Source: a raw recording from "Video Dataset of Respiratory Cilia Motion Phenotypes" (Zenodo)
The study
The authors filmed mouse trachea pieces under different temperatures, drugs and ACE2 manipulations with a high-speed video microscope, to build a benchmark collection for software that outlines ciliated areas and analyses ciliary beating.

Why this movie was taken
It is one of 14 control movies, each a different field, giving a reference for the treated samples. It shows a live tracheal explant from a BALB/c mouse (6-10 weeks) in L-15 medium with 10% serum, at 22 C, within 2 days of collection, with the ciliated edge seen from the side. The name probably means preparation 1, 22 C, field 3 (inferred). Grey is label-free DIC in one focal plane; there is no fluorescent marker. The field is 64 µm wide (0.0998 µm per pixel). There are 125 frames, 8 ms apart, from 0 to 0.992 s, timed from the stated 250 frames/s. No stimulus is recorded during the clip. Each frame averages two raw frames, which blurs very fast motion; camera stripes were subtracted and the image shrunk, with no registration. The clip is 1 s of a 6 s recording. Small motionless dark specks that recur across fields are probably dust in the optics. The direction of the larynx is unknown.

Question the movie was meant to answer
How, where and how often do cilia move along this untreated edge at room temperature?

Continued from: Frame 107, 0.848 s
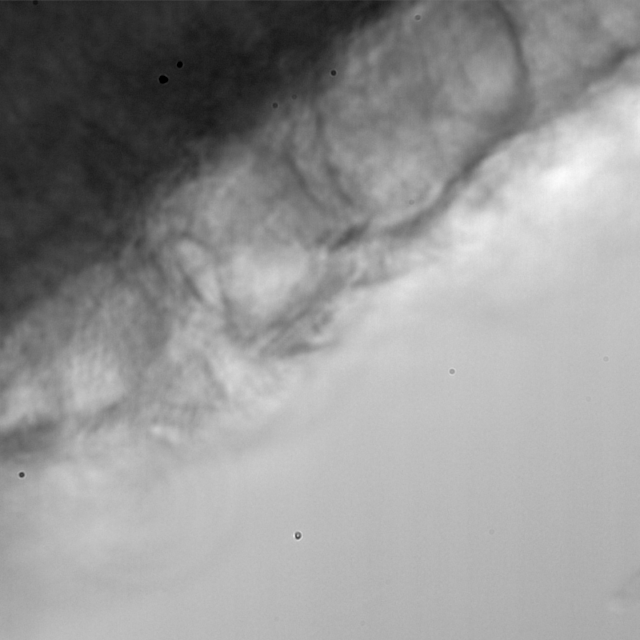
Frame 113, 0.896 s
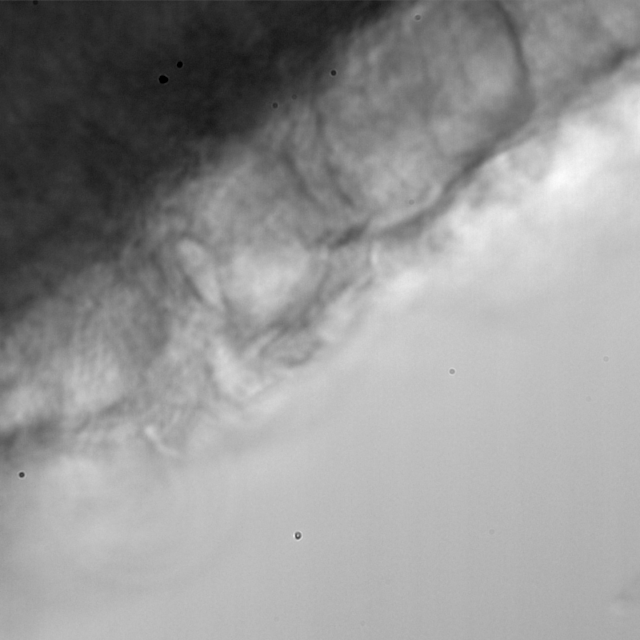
The small cell's cilia divide into two subgroups again, so their roughly 4 Hz cycle passes another check. The dark strand reaching into the lumen draws in and curls by 0.872 s, and by 0.888-0.896 s a looped tuft stands apart from a band reaching along the flank toward the large cell, with paler medium between them. The tuft was divided like this at 0.392 and 0.640 s, so the repeat is about 250 ms. Subgroups probably reach different stages of dynein-driven bending in a consistent order.

By the large cell, the strand remnant and crosswise shafts retract toward the small cell by about 0.872 s, leaving short, uneven fringes. The pointed fringe is less distinct than at 0.640 s, so beats vary in shape. Farther along, a rounded tuft of cilia bulges out from about 0.864 s.

In the next recess, the curl lengthens into a sharp hook that is clearest near 0.88 s, about 320 ms after its last peak near 0.56 s. Its slower rhythm, just over 3 Hz, fits cilia that beat independently of the two groups near 4 Hz, or bend differently through the focal plane.

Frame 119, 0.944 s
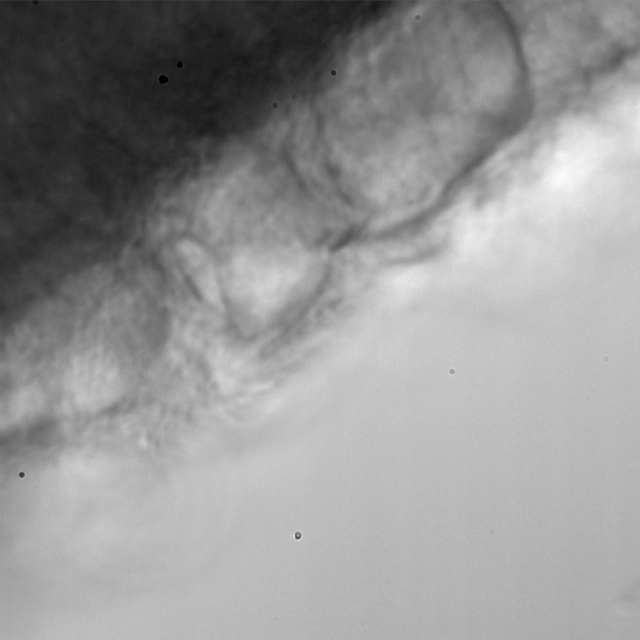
The cilia by the large cell begin their fourth alignment, so the rhythm holds for another turn. Their uneven fringe gathers into a blunt patch by 0.920-0.928 s, then a short strand sharpens along its lumen-facing margin by 0.936-0.944 s, still separated from the small cell's flank. Successive onsets now lie about 270, 215 and 215 ms apart, averaging just over 4 Hz with variation between beats. The strand probably marks shafts or tips coming into step as their dynein-driven bends coincide.

The small cell's looped tuft loosens by about 0.912 s, and slanting shafts fill the gap along its flank by 0.928-0.944 s, about 240-250 ms after the comparable fringe. Both groups therefore remain roughly in step. In the next recess, the hook shrinks to a pale remnant by about 0.928 s, nearly 300 ms after the previous curl faded, in keeping with its own slower rhythm. Farther along the large cell, the rounded tuft flattens into streaks along the surface.

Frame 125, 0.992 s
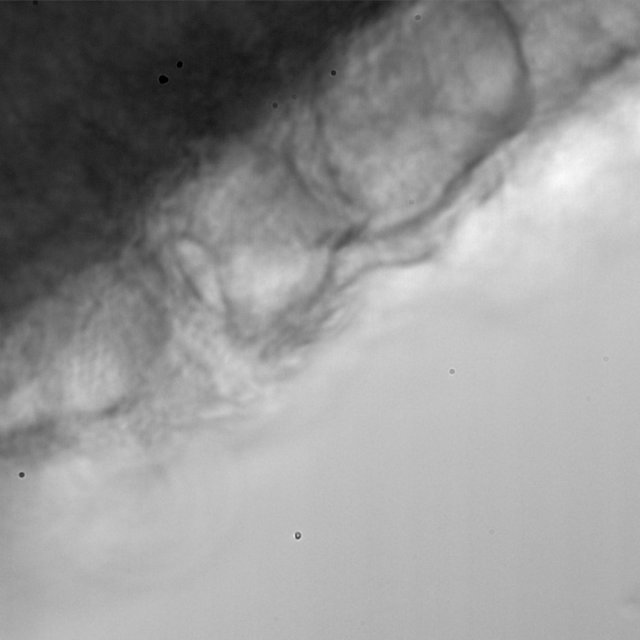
The cilia by the large cell complete their fourth alignment. Their short strand lengthens through 0.952-0.960 s, meets the small cell's flank by about 0.968-0.976 s and remains joined at the end, probably as dynein-driven bends again bring neighbouring shafts into step. Joinings have been about 275, 215 and 215 ms apart, averaging just over 4 Hz.

The small cell's slanting cilia swing briefly toward the large cell around 0.952 s, as they have once in each cycle, then gather into a dark, ragged bundle by 0.984-0.992 s, about 245 ms after its counterpart. Both groups again reach these postures nearly together. Fluid coupling could explain this, but so could similar independent rates.

In the next recess, a straight, pale strand sharpens at the lumen margin, while short tufts gather farther along the large cell and beyond the recess, so activity is spread along the edge. Cell bodies stay still. About four cycles thus support a slow, somewhat variable beat near 4 Hz in these two groups at 22 C. Their visible motion runs mostly toward the recess with a brief return, but which part is the effective stroke, and what drives the particles, remain unresolved.

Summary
Multiciliated cells in the tracheal lining move fluid by bending their cilia, as axonemal dyneins use ATP to slide microtubule doublets. Along this edge, rounded cells hold still while the cilia between and on them change posture continuously. Beside the large cell, cilia probably fall into step as a long strand, spread into crosswise shafts, draw back toward the small cell as a fringe and realign. The strand is present at 0 s, is lost by 0.160 s, and rejoins the small cell's flank near 0.264, 0.54, 0.755 and 0.972 s. The small cell's cilia bunch, open into a fan, divide and spread back along the flank, with dark bundles near 0.27, 0.51, 0.74 and 0.99 s. On both cells contrast travels mostly from the large cell toward the next recess; on the small cell a brief return swing comes near 0.22, 0.49, 0.71 and 0.95 s. A curl in the next recess sharpens about every 300 ms, near 0.26, 0.56 and 0.88 s. Two particles drift at about 9-10 µm/s, obliquely toward the large cell's side and away from the tissue, which ciliary flow or bulk drift could explain.

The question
Largely answered for two groups, partly for the edge. Cilia move along the large cell, on the small cell's flank, in the next recess and on the neighbour beyond. In the two clearest groups postures repeat about every 250 ms, near 4 Hz, with single intervals of 215-275 ms. The recess repeats near 3.3 Hz, and cilia farther along the large cell show no clear rate. Shafts overlap and leave focus, so the predominant travel toward the recess could be a slow stroke or a wave of bending, and effective and recovery strokes cannot be separated. This field is slow: motion in two control fields of the same series is strongest near 6 Hz, and mouse trachea in similar medium beat at 12.6 Hz at 22-24 C (PMC4199259). The rate depends on the stated frame rate, and one second gives only about four cycles.

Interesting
First, the small and large cells' groups reach matching postures nearly together for about three cycles, while the recess keeps a slower rhythm. Fluid coupling between the two, or similar independent rates, could do this. Confidence is moderate for the timing, low for coupling. Phase tracking over the full 6 s, then ablating one group or raising viscosity, would test it.

Second, contrast on both cells travels toward the recess, roughly against the along-edge part of the particle drift. This could be a slow recovery stroke seen in focus, or a bending wave running against the flow. Confidence is high for the travel, low for its meaning. Faster imaging of single labelled cilia, with beads near the tips, would separate these.

Third, cilia keep beating beside a rounded cell about 20 µm across. If they are its own, a swollen or extruding ciliated cell may retain dynein activity. Confidence is low, since they could belong to a neighbour. A viability dye during filming, then acetylated tubulin and junction staining, would tell.

